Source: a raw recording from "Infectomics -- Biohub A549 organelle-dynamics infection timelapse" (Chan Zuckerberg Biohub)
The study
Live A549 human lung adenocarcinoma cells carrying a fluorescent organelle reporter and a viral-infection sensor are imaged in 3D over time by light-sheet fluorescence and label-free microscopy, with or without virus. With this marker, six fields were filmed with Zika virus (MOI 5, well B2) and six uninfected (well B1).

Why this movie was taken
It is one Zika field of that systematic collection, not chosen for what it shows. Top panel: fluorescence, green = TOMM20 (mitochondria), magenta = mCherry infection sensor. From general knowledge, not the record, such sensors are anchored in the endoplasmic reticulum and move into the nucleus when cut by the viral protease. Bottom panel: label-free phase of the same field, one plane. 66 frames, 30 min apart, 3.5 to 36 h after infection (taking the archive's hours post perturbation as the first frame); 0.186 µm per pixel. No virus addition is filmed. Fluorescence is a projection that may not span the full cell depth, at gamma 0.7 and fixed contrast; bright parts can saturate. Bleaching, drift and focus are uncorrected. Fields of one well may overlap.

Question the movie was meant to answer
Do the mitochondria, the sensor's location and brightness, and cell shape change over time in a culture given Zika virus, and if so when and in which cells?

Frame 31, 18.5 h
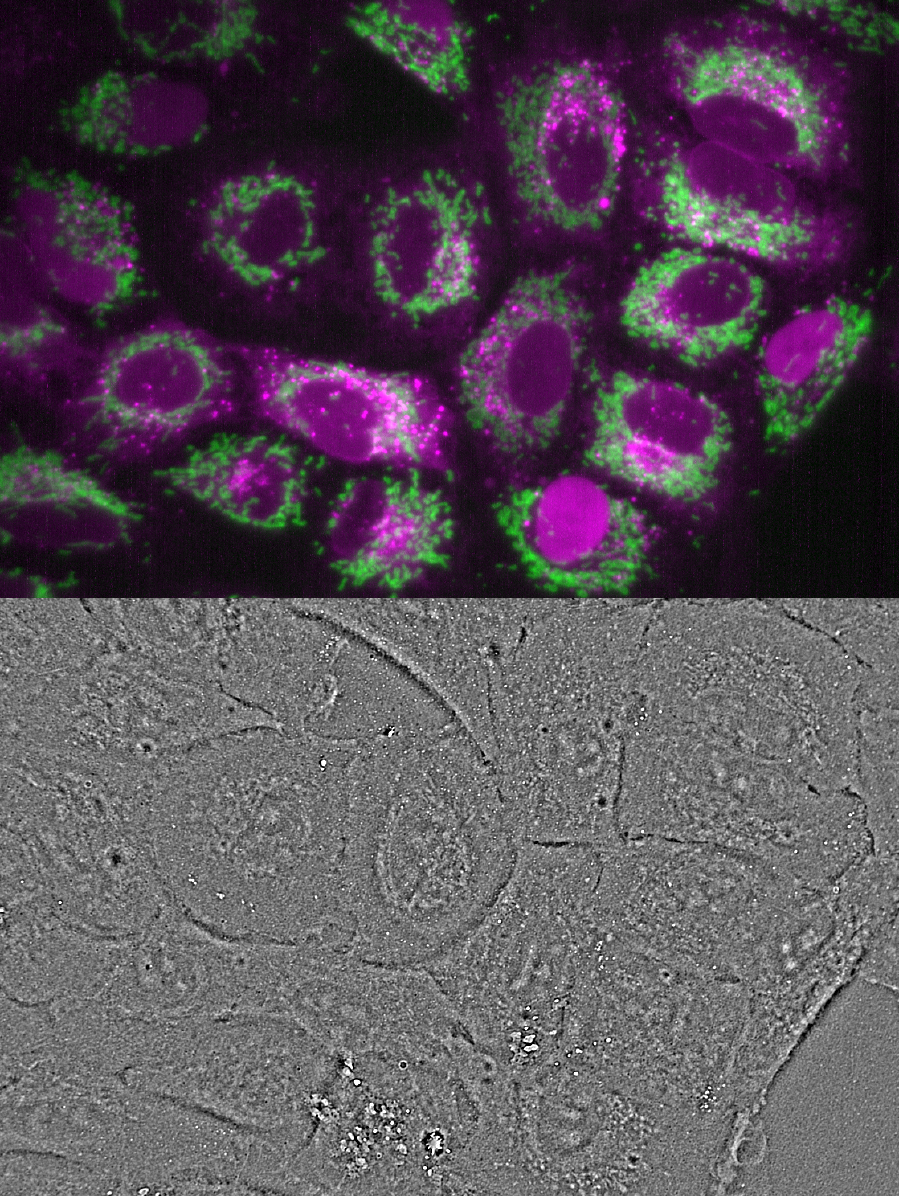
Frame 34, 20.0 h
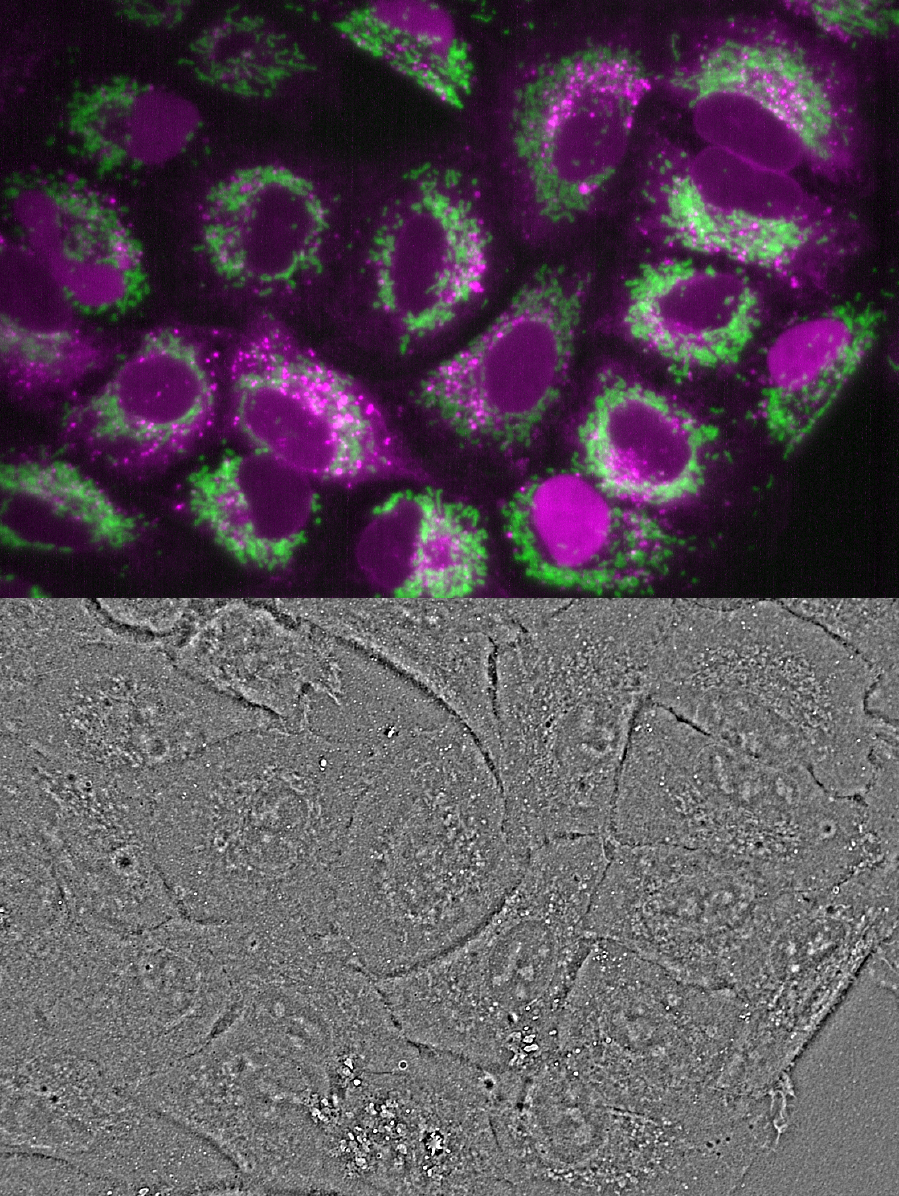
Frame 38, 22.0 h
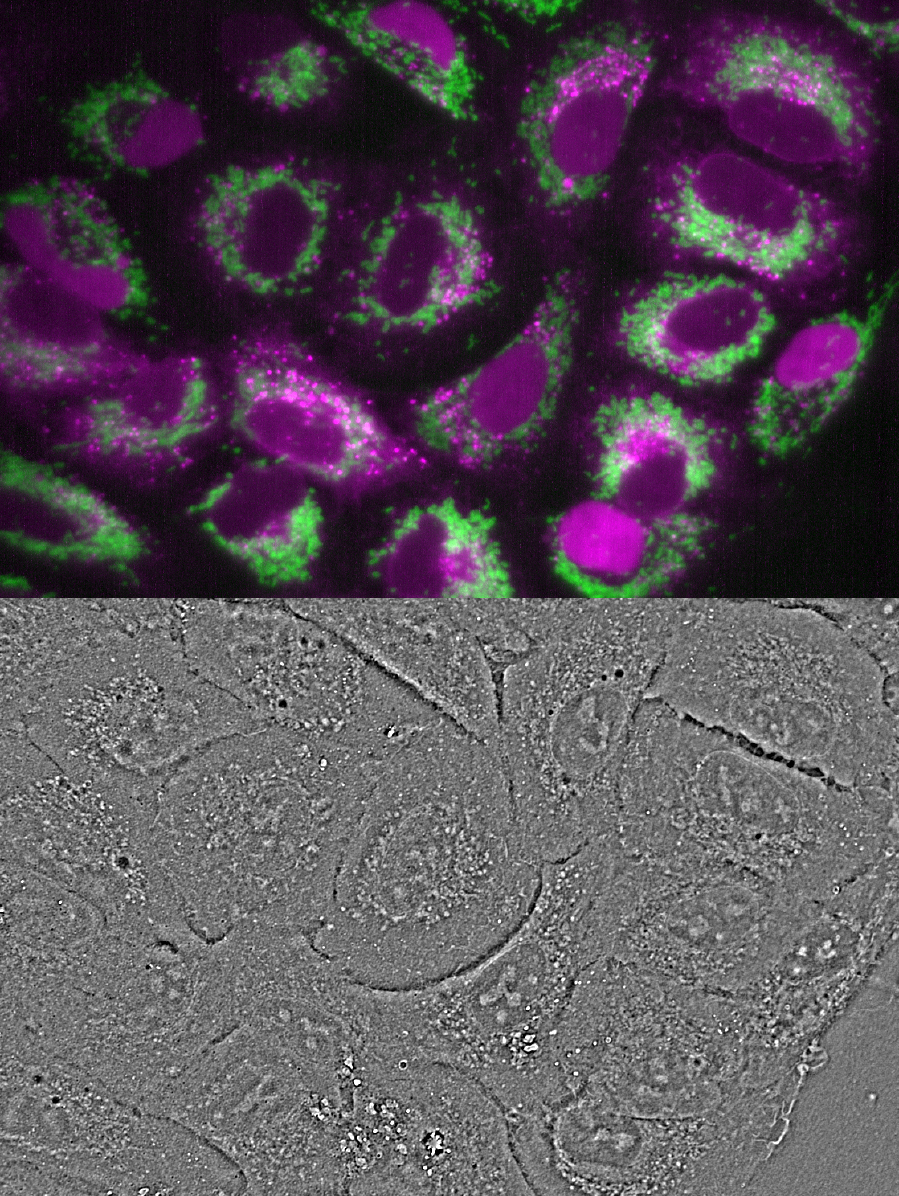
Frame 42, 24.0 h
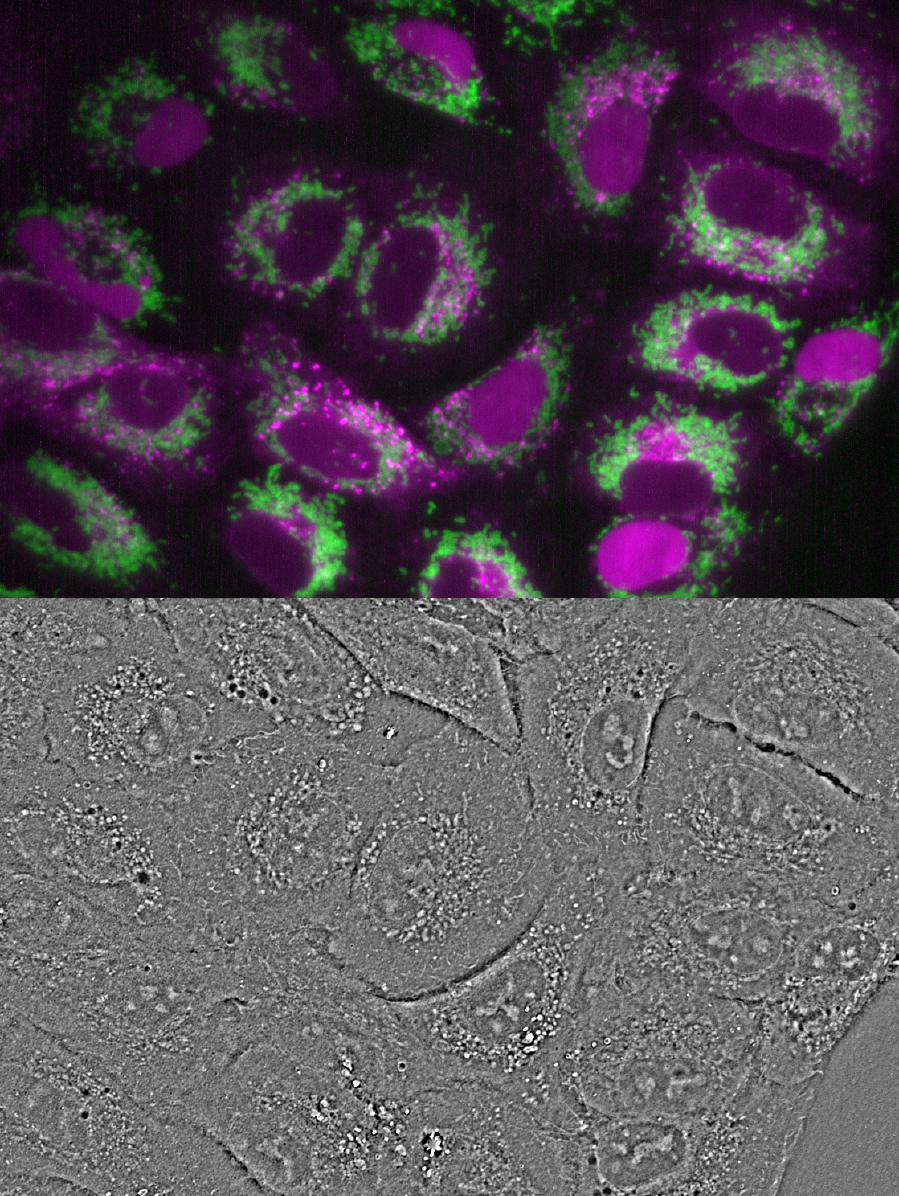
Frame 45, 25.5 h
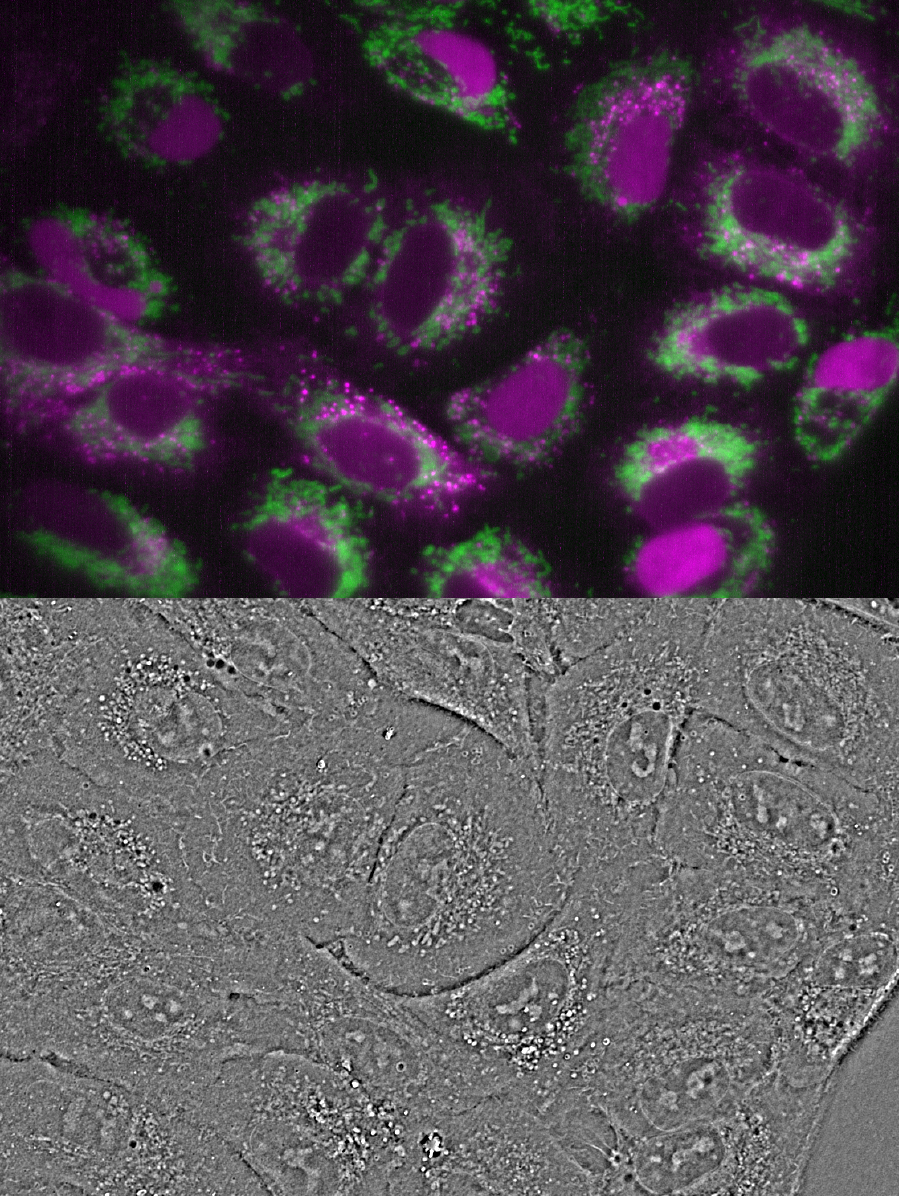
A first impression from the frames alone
Cytopathic shape change is closer to synchronous than sensor onset. Seen: the lower-centre and edge nuclei brighten about 7 h before the far-left and upper-left nuclei are clearly bright, yet all four cells become lobed, retracted or vacuolated within about 28-31.5 h. The lag is therefore about 20 h in the early pair and 10-13 h in the late pair. Inference: shape change may follow time since virus addition, a culture-wide or paracrine trigger, or a final viral load, rather than a fixed delay after detectable protease activity. Mitosis at 14 h may also have delayed detection in the late pair by dispersing or diluting nuclear mCherry.

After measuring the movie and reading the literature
Zika-infected cells change shape at scattered times
Four Zika-infected cells in one film change shape within about 2.5 hours of each other, but 22 scored cells from five films of the same well do so anywhere from 23.5 to 34.5 hours and four more not clearly by 36 hours, so the apparent synchrony does not hold, and the films cannot say what sets the timing.

Against the finding first: in 22 scorable sensor-positive cells from five fields of one Zika well, first shape change runs from 23.5 to 34.5 h, and four more cells show none clearly by 36 h. Timed by half-maximum, sensor onset is the tighter event (SD 1.25 against 2.44 h, n=19; ratio CI 1.26-2.78), although adding two late-onset sister cells makes the two equal (2.49 against 2.73 h), and a nucleus-to-cytoplasm ratio leans the other way without significance (3.4 against 2.7 h). 'Closer to synchronous' is therefore not supported.

What the first reader saw is nonetheless there. Four cells become lobed, vacuolated or retracted at 28.5, 30.5, 30.5 and about 31 h. But they are 4 of 6 scored cells in that film: a central cell disintegrates at 26 h and its sister rounds at about 34.5 h. The onset gap depends on the measure: about 3 h by half-maximum, about 6 h by ratio, and larger with an absolute cutoff because the 'late' pair is two to four times dimmer.

Does shape change follow onset by a fixed delay? The lag ranges from 4.5 to 16.5 h, and no test gives a positive onset-event correlation that differs from zero: -0.07 (n=21), -0.04 in the other fields alone (n=15), +0.11 with four censored cells ranked last (n=25); the ratio measure gives -0.52. Simulation shows that a fixed lag would rarely produce this if times are good to 1.5 h, but easily could match the lag spread with 2 h errors. Manual, unblinded scoring of gradual changes may well be that uncertain, so the matter is open.

The cause is untested. Every cell received virus at once, so a clock from virus addition and a variable cell-by-cell delay look the same. A culture-wide trigger fits poorly with scattered times and with dim-nucleus neighbours that stay intact or divide, but those were not counted. The one control field opened shows no bright nuclei (0.15-0.23 against 0.45-0.60 in Zika fields at 21 h, 0.24-0.44 at 36 h) and no vacuolated cells.

Could the images create it? Gamma was undone and saturation affects only the brightest nuclei (some reach 1.0). The projection may miss part of the depth, uneven light dims the left side, and focus shifts may move first-event times by 1-2 h. None makes vacuoles, but all can create an apparent onset gap.

No paper accompanies the record. PMC5850402 already timed death after reporter translocation in Zika-infected A549 cells and found a broad distribution, not paracrine. Little is left as new.

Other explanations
(1) Noisy clock running from virus addition: possible (about 35% as a contributor). For: no positive onset-event relation; many events at 27-31 h. Against: 11 h spread and survivors at 36 h. All cells got virus together, so it cannot be separated from a variable delay.
(2) Culture-wide or paracrine trigger: unlikely (about 10%). Against: scattered times; some dim-nucleus cells stay intact and mitoses occur at 27.5, 32 and 36 h in the main film. These neighbours were seen, not counted. PMC5850402 argues against it in A549.
(3) Fixed delay after protease onset, blurred by measurement error: about 15%. For: the CD/UC sister pair keeps its order (onset 21.5 and 27.5, event 26 and 34.5); a 2 h error would hide it. Against: lag SD and no positive correlation.
(4) Final viral load: not tested; sensor brightness varies with expression and illumination.
(5) Mitotic dilution delayed FL and UL: not needed, not excluded. Their 18.5-19.5 h lies within the 16-20 h of most other cells.
(6) Focus: phase texture around FL and UL drops at about 26-28 h while field-wide texture is steady (11.3-12.2). It could shift their first-event times by 1-2 h but not create vacuoles.

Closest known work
PMC5850402 (opened), nearest: NS2B-NS3-cleaved NLS-GFP reporter in A549 with Zika at MOI 10. Same cell line, virus and sensor principle; per-cell time from nuclear translocation to death by DIC (Fig 5, from text and caption). More than 50% die within 16 h of translocation, about 80% by 40 h, reporter-negative cells under 10%; authors conclude cell-autonomous, likely not paracrine. Differs: cumulative death rather than lag against onset per cell in the passages read, and death rather than first shape change. Left as new: only the missing onset-event relation, which is weak here.
PMC9640912 (opened): ER-anchored flavivirus reporter, dengue in U2OS; translocation from ~8 h, half-maximum ~14 h; no death timing in the passages read.
PMC8310316 (opened): chromatin condensation then permeabilisation waves in plaques of other viruses.
PMC5671993 (abstract opening only): HSV-1 gene expression onset varies by more than 3 h between cells.
PMC8100109 (abstract opening only): single-cell poliovirus replication model.
PMC9555206 (abstract opening only): Zika vacuoles as a sign of paraptosis in neural progenitors.

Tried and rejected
Automatic segmentation of bright nuclei mixed nuclei with cytoplasmic puncta; replaced by keypoint tracks. Baseline-multiple thresholds failed for cells followed from mitosis. Automatic phase-contrast events missed edge cells and were confused by passing debris. It disagreed with my reading in some cells: other3 B 27.5 against 23.5 h, other2 F 27.5 against 24, other5 D 33.5 against 29 (it picks collapse, I scored first vacuoles or lobes), and no event for other3 C, other4 B, other5 A and B. Cells at frame edges (main T, other2 C and J) were left out; other4 D was tracked too late for a lag. UC and CD half-max was recomputed after a post-mitotic trough, and conclusions about spread depend on including them. Field cross-correlation: maximum 0.53, no clear duplicate, narrow overlap not excluded.

